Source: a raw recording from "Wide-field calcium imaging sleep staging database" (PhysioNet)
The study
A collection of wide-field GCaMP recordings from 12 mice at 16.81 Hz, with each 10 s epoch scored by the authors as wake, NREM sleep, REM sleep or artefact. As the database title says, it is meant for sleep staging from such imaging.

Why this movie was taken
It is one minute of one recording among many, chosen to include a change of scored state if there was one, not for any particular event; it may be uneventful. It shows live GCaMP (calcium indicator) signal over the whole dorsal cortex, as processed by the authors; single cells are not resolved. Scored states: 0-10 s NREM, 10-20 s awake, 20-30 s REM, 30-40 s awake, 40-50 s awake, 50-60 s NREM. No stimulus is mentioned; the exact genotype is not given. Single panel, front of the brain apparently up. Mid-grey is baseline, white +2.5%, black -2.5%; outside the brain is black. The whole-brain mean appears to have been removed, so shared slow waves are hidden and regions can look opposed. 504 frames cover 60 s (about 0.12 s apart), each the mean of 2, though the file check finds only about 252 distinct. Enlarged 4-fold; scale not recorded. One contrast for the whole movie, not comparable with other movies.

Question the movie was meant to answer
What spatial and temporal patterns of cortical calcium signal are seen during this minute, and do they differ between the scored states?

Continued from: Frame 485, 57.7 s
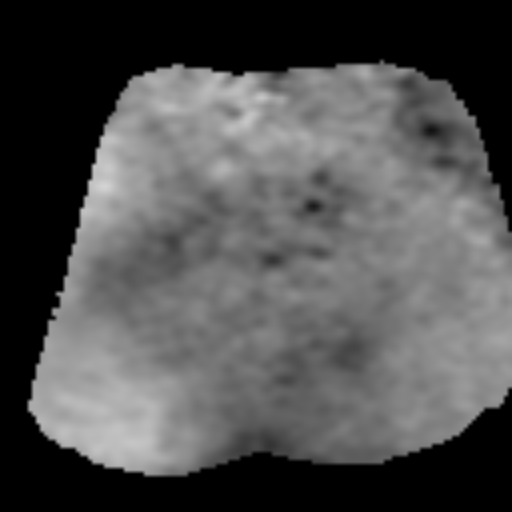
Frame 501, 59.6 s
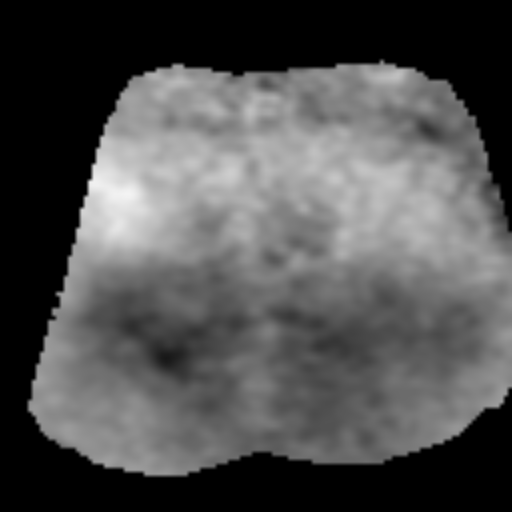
In the last seconds of scored NREM, the cortex stays nearly even until about 58.7 s, then divides front to back again. Opposite the former frontal patch, the somatosensory dip shifts backward into parietal cortex while the visual high fades in place, so I see no forward-travelling up state there. From 59.0 s, parietal and medial visual areas sink on both sides, the low widening laterally by 59.6 s. Sensorimotor areas ahead rise together, most strongly at the lateral edge of the hemisphere opposite the patch.

The opposition has now peaked near 52.7, 54.9 and 56.5 s and is building again, at uneven intervals of roughly one and a half to three seconds or more. That fits recurring posterior down states against renewed sensorimotor firing better than one return did, though mean removal still exaggerates it. No off-scale frontal patch accompanies this cycle, so that disturbance is not needed to produce it. Posterior midline cortex, probably retrosplenial, stays nearer the mean than its flanks.

Similar paired highs and lows occurred in wake and REM, so this minute gives no map unique to one state.

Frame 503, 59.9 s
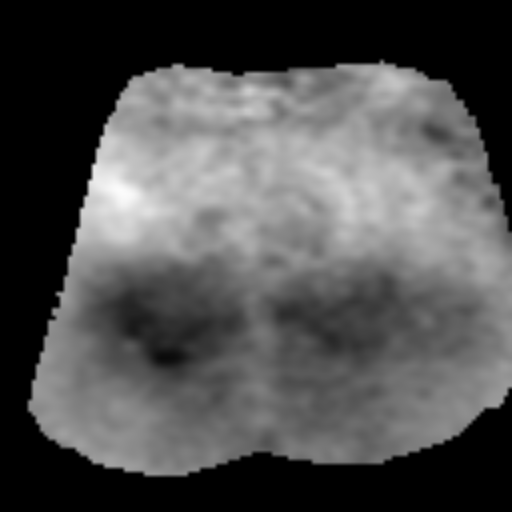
In the last fraction of a second of scored NREM, the posterior low is still deepening and becomes more focused in parietal and adjoining anterior visual cortex on both sides. The deepest point stays in the hemisphere with the lateral sensorimotor high. In the other hemisphere, more posterior visual cortex moves back toward the mean by 59.9 s, so the widening I described at 59.6 s does not continue as a spread over all of visual cortex. Neurons in these parietal areas may be entering a down state together through callosal and thalamic coupling while their neighbours recover, but the minute ends before any rebound.

Sensorimotor cortex ahead stays high and becomes more even across the midline, which mean removal may exaggerate. The midline strip, probably retrosplenial, stands out more clearly as its flanks fall. Its narrow course follows the sagittal sinus, so a vessel signal may contribute. Shifting arcs in medial motor cortex likewise suggest vessels or slight movement rather than local firing.

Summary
Cortical neurons admit calcium when they fire, so GCaMP reports pooled regional activity, here relative to a removed brain-wide mean. Callosal and thalamic connections probably explain why matching areas of the two hemispheres mostly changed together. In the first NREM epoch, motor lows came and went (1.9, 4-5 s), one advanced into frontal cortex, and paired somatosensory-parietal highs emerged over low visual cortex (7.6 s), continuing into scored wake. A medial-low, lateral-high pattern formed by 17.8 s, before REM scoring, and deepened through 29.3 s. In later wake, the somatosensory-parietal highs peaked, shrank and recovered (31.7-42.9 s), surged on both sides at 43.5 s, then in one hemisphere far more than the other (44.7-46.0 s). Activity moved briefly forward around 48.4-49.1 s. In the final NREM epoch, posterior cortex fell repeatedly while sensorimotor cortex rose, with the low becoming focused in parietal and adjoining visual cortex by 59.9 s. Off-scale edge patches and vessel-like arcs point to optical, movement or blood signals in all three states, so frontal and lateral-edge changes are the least safely neuronal.

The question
The movie answers partly. The spatial patterns are clear: broad, mostly bilateral divisions between sensorimotor or somatosensory areas and visual, parietal or medial areas, changing over about half a second to several seconds. Differences in the maps between states are not established. The somatosensory highs and visual lows of scored REM (21.7 s) also appear in wake (42.9 s), and the two NREM epochs differ strongly (their mean maps correlate at -0.5). Another minute from this mouse shows a REM-like map in NREM and wake, and in scored REM a front-high, posterior-low map like the last NREM epoch here. Timing differs more: maps one second apart correlate at 0.61 and 0.73 in the two NREM epochs but 0.92 in REM. Wake spans 0.79-0.91 here and more widely in other minutes from this mouse, so steadiness does not identify a state either. With one REM epoch, coarse scoring and the shared signal removed, slow waves and state-specific maps cannot be judged.

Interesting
1. REM is scored directly after wake, which is unusual in healthy mice, and the cortical pattern crosses that boundary with only gradual change (17.8-29.3 s). Visual cortex stays low, whereas other mouse imaging finds it more active in REM (PMC9653484). The wake epoch may include a transition, or the REM epoch may be quiet wake. Confidence is low to moderate. EEG and EMG rescored in shorter epochs would test this.

2. Somatosensory-parietal cortex is high in the first NREM epoch but repeatedly low in the last, at uneven intervals of about one and a half to three seconds or more. NREM may contain substates, or local down states may favour different areas at different times. The reversal is clear, its cause uncertain. Restoring the global signal and adding local field recordings across many epochs would test it.

3. One somatosensory cortex surges well beyond its partner (44.7-46.0 s) after a shared rise, perhaps from opposite-side touch or self-movement that briefly overrides bilateral coupling. I am moderately confident it is neuronal, but unsure of the trigger. Whisker and paw video, controlled touch and a blood-corrected reference channel would test it.

